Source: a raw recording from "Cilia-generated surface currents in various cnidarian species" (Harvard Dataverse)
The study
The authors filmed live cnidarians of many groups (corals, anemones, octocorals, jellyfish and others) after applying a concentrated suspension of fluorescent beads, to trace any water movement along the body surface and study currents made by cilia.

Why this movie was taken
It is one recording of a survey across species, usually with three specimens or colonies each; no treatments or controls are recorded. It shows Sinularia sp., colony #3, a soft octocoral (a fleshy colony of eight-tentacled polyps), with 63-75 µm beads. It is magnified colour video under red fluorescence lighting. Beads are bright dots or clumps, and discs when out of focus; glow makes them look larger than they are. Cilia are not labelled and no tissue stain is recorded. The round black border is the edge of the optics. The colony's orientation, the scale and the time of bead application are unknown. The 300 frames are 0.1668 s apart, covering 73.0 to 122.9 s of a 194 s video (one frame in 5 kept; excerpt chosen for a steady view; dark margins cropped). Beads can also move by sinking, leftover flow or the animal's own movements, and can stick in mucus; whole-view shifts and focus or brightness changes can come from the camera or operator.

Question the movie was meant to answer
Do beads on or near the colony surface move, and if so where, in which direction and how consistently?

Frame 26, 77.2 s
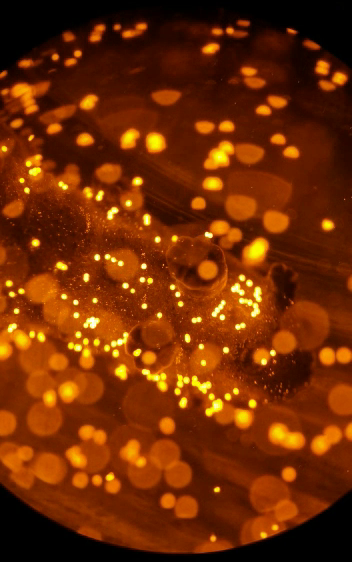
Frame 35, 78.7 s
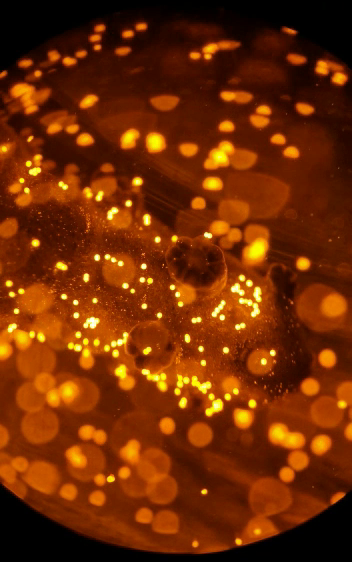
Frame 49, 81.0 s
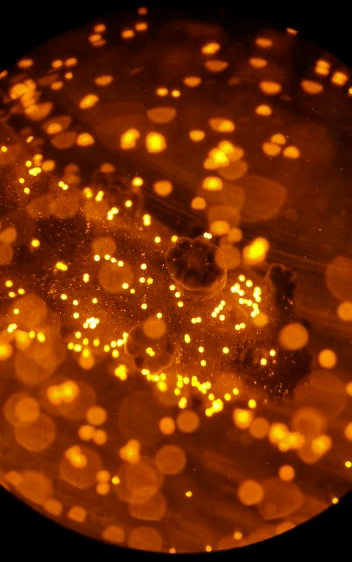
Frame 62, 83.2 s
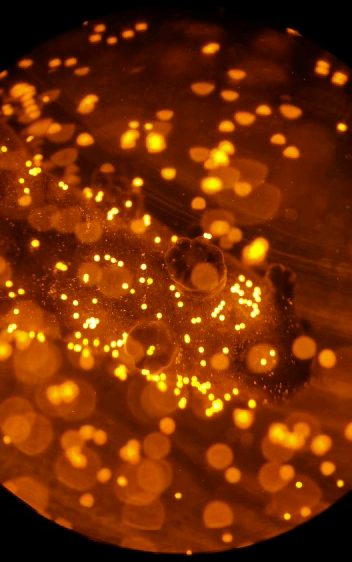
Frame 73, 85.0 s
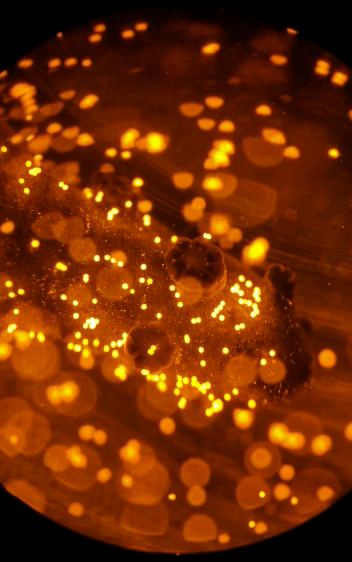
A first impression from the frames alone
Bead pair reverses toward the disc centre and rocks back and forth before lying still. Seen (notes 2-7): the pair nearly stops, moves back toward the centre against the overhead drift, turns about 90 degrees one way and about 100 back, then stays put. Inference: steady shear over a flat surface would not readily rock a pair both ways. A local eddy, oral-disc or tentacle cilia, small tissue movements, or rolling into folds could. It is the clearest movement tied to a polyp, yet ingestion is not shown.

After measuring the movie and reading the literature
Bead pair flops into polyp cup, probably passively
Two stuck-together tracer beads sank into a soft-coral polyp, moved back to its centre against the water drift above, flopped to and fro and stopped; four other beads or clumps beside the colony also moved against the drift, so a sheltered bottom current plus sinking is a likelier cause of the return than the polyp, though the flopping itself is unexplained.

Untested first: flow in the cup, its slope, transparent tissue, and arrest of cilia or muscle cannot be examined in these files. What follows on cause is inference from comparison.

Seen: two adhering tracer beads settle into the lower polyp of one Sinularia colony. They drift down-left while coming into focus, halt near frame 24, then move 10.7 px back toward the centre over 11 frames while beads in the water continue down-left. The projected axis swings -87, +108, -45 and +20 degrees, and the pair then lies still near the centre. In the big swings the projected separation shrinks from 4.4 to 2.6 and 1.7 px, so the beads tip out of the image plane. The quoted angles are therefore partly a projection effect. This is one event.

Does the polyp do it? Of 19 landing tracks in the movie, 5 run at least 14 px against the drift: this pair and four objects beside the colony, all in the lower left, down-drift side. Of 12 landings above the colony, on plain colony surface or lower right, none exceeds 8 px; two below the colony are intermediate. The four move nearly parallel to the pair. Motion against the drift is thus not confined to the polyp, and slow return flow near the bottom, plus a downhill roll in the cup, would explain the return.

The comparison has limits. Only one of the four is seen to turn round; the other three are already moving against the drift when first tracked. They are slower (peak 0.64-0.87 against 1.19 px/frame), and they sink out of focus while the pair stays on its support. The one that turns is itself a doublet that tips as it settles, but none of the 18 is shown to flop both ways. A dip in bulk water speed overlaps the second swing but not the first or third.

The tissue gives little sign of activity: central specks stay within about 0.25 px through frames 26-71. A fold does appear in the upper polyp by frame 140, so polyps can move, though later and elsewhere. Small or transparent tissue movement and mouth cilia remain possible.

The nearest paper opened, the source paper PMC13111671, reports no surface currents in Sinularia and no extending surface cilia, with cilia inside the gastrovascular system. A gorgonian flow model shows reversed flow behind polyps at higher speeds. What is left as new is one bead-pair track.

Verdict: observation confirmed; tie to polyp activity not shown; passive return and settling preferred at about 72%, with the two-way flop its weakest part. Low interest.

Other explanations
1. Small movement of tentacle, pinnule or mouth tissue: about 13%. For: near-pivot about one bead; a fold appears in the upper polyp by f140. Against: central specks still within about 0.25 px; lower-cup tissue regions shift only a few tenths of a pixel through the swings; the fold is later and in another polyp. Transparent tissue is not excluded.
2. Cilia of the mouth or pharynx: about 8%. For: it stops near the centre; octocoral gastrovascular cavities are densely ciliated; it is faster than the off-colony controls. Against: no ingestion by f300; against-drift motion also occurs off the colony; no extending surface cilia are reported for Sinularia.
3. Pulse in the water causes the flops: about 5% as sole cause, possible contributor. Bulk along-drift speed dips from about 2.1-2.4 to 1.8-2.0 px/frame around f44-55 and returns to 2.4 by f56, overlapping the second swing (f48-57), but which beads are sampled changes and there is no matching dip at the first or third swing.
4. Unrelated beads or camera motion: under 2%; continuous pairing, static references.

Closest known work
PMC13111671 (opened in passages), nearest paper: same study and genus; absence of cilia-driven surface flow agrees with a passive reading. What is left beyond it is one described bead-pair track, without a demonstrated mechanism.
PMC10038146 (opened in passages): gorgonian flow models with a recirculation zone and reversed flow downstream of polyps at the highest Reynolds number; same kind of reversal, but modelled, other octocorals, faster flow (12.8 cm/s). Analogy only.
PMC4782107 (abstract only, not opened): Sinularia flexibilis ingests diatoms; no bead tracks.
PMC13319206 (abstract only, not opened): beating epidermal cilia in black corals, a different group.

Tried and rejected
My first draft called the off-colony motion similar in speed and counted 4 reversals; a check narrowed this to slower motion, with 1 of 4 seen to reverse.
Phase correlation of central specks failed once the pair entered the window; template matching replaced it, with f23 failing and correlation falling to 0.58 by f80.
An automatic mask angle for the off-colony doublet is unreliable (axis ratio 1.1-1.3); tipping is judged from images.
Track lists in the other movies are contaminated by tissue motion and a shared shift at about f128-141 in colony #2; not used as repeats.
An out-of-focus disc overlaps the pair near f54, but the swing starts by f48-50.
The landing screen uses thresholds I chose, one global drift correction that may leave a few px locally, and automatic links not all checked by eye; the 7.5-11.7 px runs are ambiguous. First tissue script failed.

